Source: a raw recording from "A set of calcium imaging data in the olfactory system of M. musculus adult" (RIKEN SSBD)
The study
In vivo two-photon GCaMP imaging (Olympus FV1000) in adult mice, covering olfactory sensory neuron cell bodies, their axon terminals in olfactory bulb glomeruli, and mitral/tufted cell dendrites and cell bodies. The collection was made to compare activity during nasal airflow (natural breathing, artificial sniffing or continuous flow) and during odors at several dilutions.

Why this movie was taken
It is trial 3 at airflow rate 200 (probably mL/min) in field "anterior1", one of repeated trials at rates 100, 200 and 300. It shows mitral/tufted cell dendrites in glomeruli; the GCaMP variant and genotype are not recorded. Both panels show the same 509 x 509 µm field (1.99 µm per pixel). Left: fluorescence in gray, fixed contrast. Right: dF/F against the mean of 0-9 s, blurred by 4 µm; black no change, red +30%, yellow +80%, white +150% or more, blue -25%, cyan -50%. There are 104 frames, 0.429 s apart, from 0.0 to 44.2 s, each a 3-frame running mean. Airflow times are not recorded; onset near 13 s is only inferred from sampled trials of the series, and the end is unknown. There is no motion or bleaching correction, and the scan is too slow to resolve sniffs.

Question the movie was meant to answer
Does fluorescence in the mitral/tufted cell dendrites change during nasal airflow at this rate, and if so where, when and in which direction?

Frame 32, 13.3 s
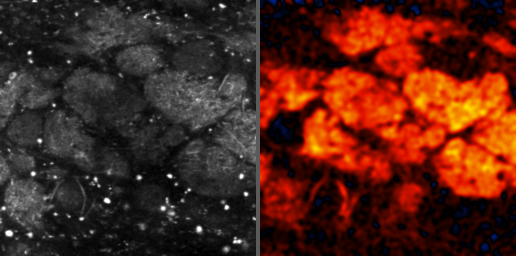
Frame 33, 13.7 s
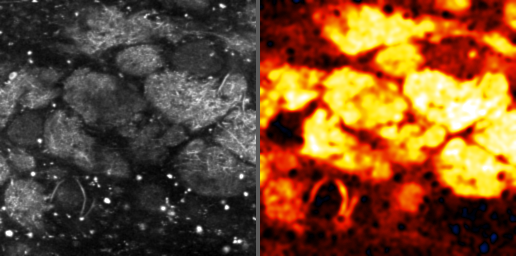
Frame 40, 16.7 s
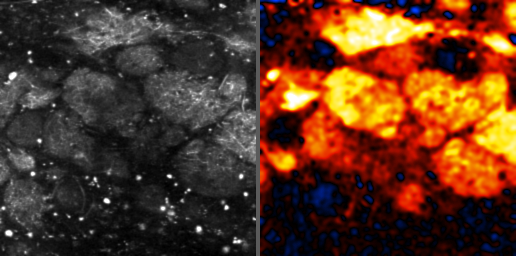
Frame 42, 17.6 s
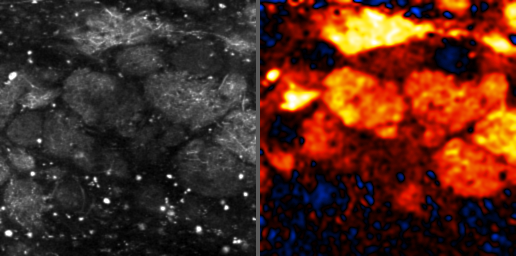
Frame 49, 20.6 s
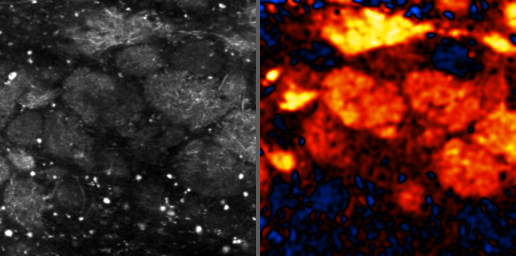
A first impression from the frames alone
A glomerulus silent during the shared excitation becomes active only after it collapses. Seen: these tufts stay at or slightly below their mean at 13.3-15.0 s while tightly packed neighbours reach about +100%. They begin to rise at 23.6-24.0 s as the others fall, reach about +32% at 29.2-29.6 s and decay over several seconds. The rise is much larger and longer than their roughly 5% event before onset. According to the notes it recurs in four other trials. Established: juxtaglomerular inhibition can suppress tufts. Inference: an OFF response, from release of lateral inhibition, post-inhibitory rebound, or late sensory input such as resumed breathing. The slow 5-6 s climb is long for simple rebound, which makes delayed input or slow loss of inhibition attractive.

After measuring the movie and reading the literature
Two smell-map units brighten as airflow ends
In one mouse's olfactory bulb, a round patch of nerve-cell branches that hardly responds while air flows through the nose lit up for several seconds around the apparent end of the flow in all six recordings examined, and a second, weaker patch did much the same.

What could not be tested comes first. No movie varies flow duration or omits flow, and no breathing, flow or sensory-input record exists, so neither cause nor true offset-locking is established. All six movies show one field, evidently in one mouse.

What is seen: most mitral/tufted tufts in this field brighten strongly around 13-15 s, adapt, and fall together at 23.6-24.0 s. One round glomerulus at the left edge does the reverse. In the main movie it stays near baseline during the plateau, peaks at +50% at 29.6 s and is half-decayed by 33 s. The same happens in 6 of 6 movies at three rates, 8.6-25 baseline SDs above its flow level in its core. Drift, saturation and gain change do not explain it. The 3-frame running mean blurs timing by about a frame but cannot create a change lasting several seconds.

Three parts of the first description fail. 'Only after the collapse' is too strong: rise and fall coincide within 1-2 frames, and in one trial the rise was slightly earlier. 'At or below its mean' at onset is wrong as measured: +14 to +27%, largest at the rim, probably neighbours' light, though the core keeps +10 to +20%. And it is not alone: a lower-right glomerulus is also brighter after than during flow in 6 of 6, marginally (2.1 SDs) in the rate-100 trial, where it was not depressed during flow.

Why it brightens is inference. Release from adjacent excitation is weakened by the rate-100 trial, where the adjacent glomerulus had adapted by 16 s without effect; but other glomeruli were still active, and the near-simultaneous first step suits release well. Rebound is weakened by the late peak and by a depressed glomerulus that never rebounds; suppression here is at most about 6% even under the most generous correction. Late size follows the field's flow response (r = 0.82, n = 6), which could be shared gain. I favour delayed, selective input after flow, such as resumed breathing or lingering odorant, at somewhat under even odds.

The nearest paper opened, PMC3578271, reports odour OFF responses in 2% of 91 responding glomerular regions; PMC3610170 warns that sniff bursts mimic them in awake mice. What remains new is the airflow setting, the mitral/tufted dendrites and the slow course, in two glomeruli of one field. Ten searches found no printed airflow case, but the source paper could not be opened and may plot it.

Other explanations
1. Release from lateral inhibition, about 25%, possibly for the first step only. For: A's rise and the neighbours' fall coincide within 1-2 frames; late size follows mean field fluorescence during flow (r = 0.82, n = 6, rates 100 and 300 with one trial each), though shared gain could do this. Against: in 100_3 the adjacent glomerulus N1 was below 20% of its peak by 16.3 s and +9% over 18-22.5 s, yet A stayed at -2%. Not decisive: T and L were still at +73 and +87%, and interneurons were not imaged.

2. Post-inhibitory rebound in A, about 10%. For: LR dips 5-13% below baseline during flow in 5 of 6. Against: LR did not dip in 100_3; glomerulus S is below baseline in 5 of 6 and never rebounds; the peak comes 5-6 s late. Suppression of A is unproven: assigning its whole onset bump to contamination gives only +1 to -5.6% during flow, about 0-2 baseline SDs.

3. Circuit after-excitation (neuromodulatory or feedback), about 10%; untested.

4. Response to flow onset with a 10-s delay, about 8%; untestable at one duration.

5. Motion, focus, bleaching or display artefact, about 2%.

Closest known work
Nearest opened: PMC3578271 (passages). Same: calcium rises at stimulus offset in mouse bulb in vivo; 2% of 91 responding glomerular regions were OFF, and in an example latency followed stimulus duration. Differs: odour not airflow, dye-loaded mixed cells not M/T-specific, 2-s pulses, duration varied. Left as new: an apparent airflow offset, M/T dendrites, a climb and decay lasting several seconds, in two glomeruli of one field.
PMC3610170 (passages): M/T glomerular GCaMP2; apparent responses at odour offset, attributed to sniff bursts in awake mice, a direct warning here. Differs: odour.
PMC8059884 (passages): glutamate and calcium in M/T tufts; slow, facilitating and suppressive dynamics follow input, with little evidence for lateral inhibition. Differs: odour; no OFF rise in the passages read.
PMC6397952 (passages): M/T cells preferring concentration decrements, likened to OFF selectivity. Differs: odour, single-sniff scale.
PMC3027679 (passages): nasal flow rate reshapes bulb odour responses under double tracheotomy in rats. Differs: electrophysiology; no airflow OFF response in the passages read.
PMC8007577 (passages): background on mechanosensory respiratory drive.
PMC11908152: M/T glomeruli; my offset and rebound terms had no match.
Patterson et al. 2013, on post-odour activity: recalled, not opened.

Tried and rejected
Motion, gain or focus change, and saturation as causes: rejected. Tile comparison: median late change -1.6%, but the 99th percentile is 43% and the maximum 58%, above A, from other real structures such as C, so it does not show A to be unique. Neuropil contamination as cause of the late rise: rejected; accepted as the probable cause of the onset bump. Measurable suppression of A during flow: not shown; the strongest correction gives +1 to -5.6%. Reduced fast fluctuation during flow as a sign of inhibition: lower in 5 of 6, higher in 200_4, over 10 frames; not relied on. A uniquely OFF: rejected. Rise strictly after the collapse: rejected. LR rise-time test failed in 100_3. My first report said LR was silent or depressed during flow in six of six; it is five of six. All 10 searches used; source paper not found.

Processing: the 3-frame running mean blurs events by about one frame each side (0.43 s), so who leads by a frame cannot be trusted, but it cannot make a climb and decay of several seconds. The dF/F uses a 0-9 s baseline; the rise is also in the linearised gray panel. Spatial smoothing adds rim contamination, not the interior late signal. This is a single plane, not a projection, so small axial shifts are untested beyond puncta and the neighbours' stability. Detector offset was not subtracted, so percentages are approximate.

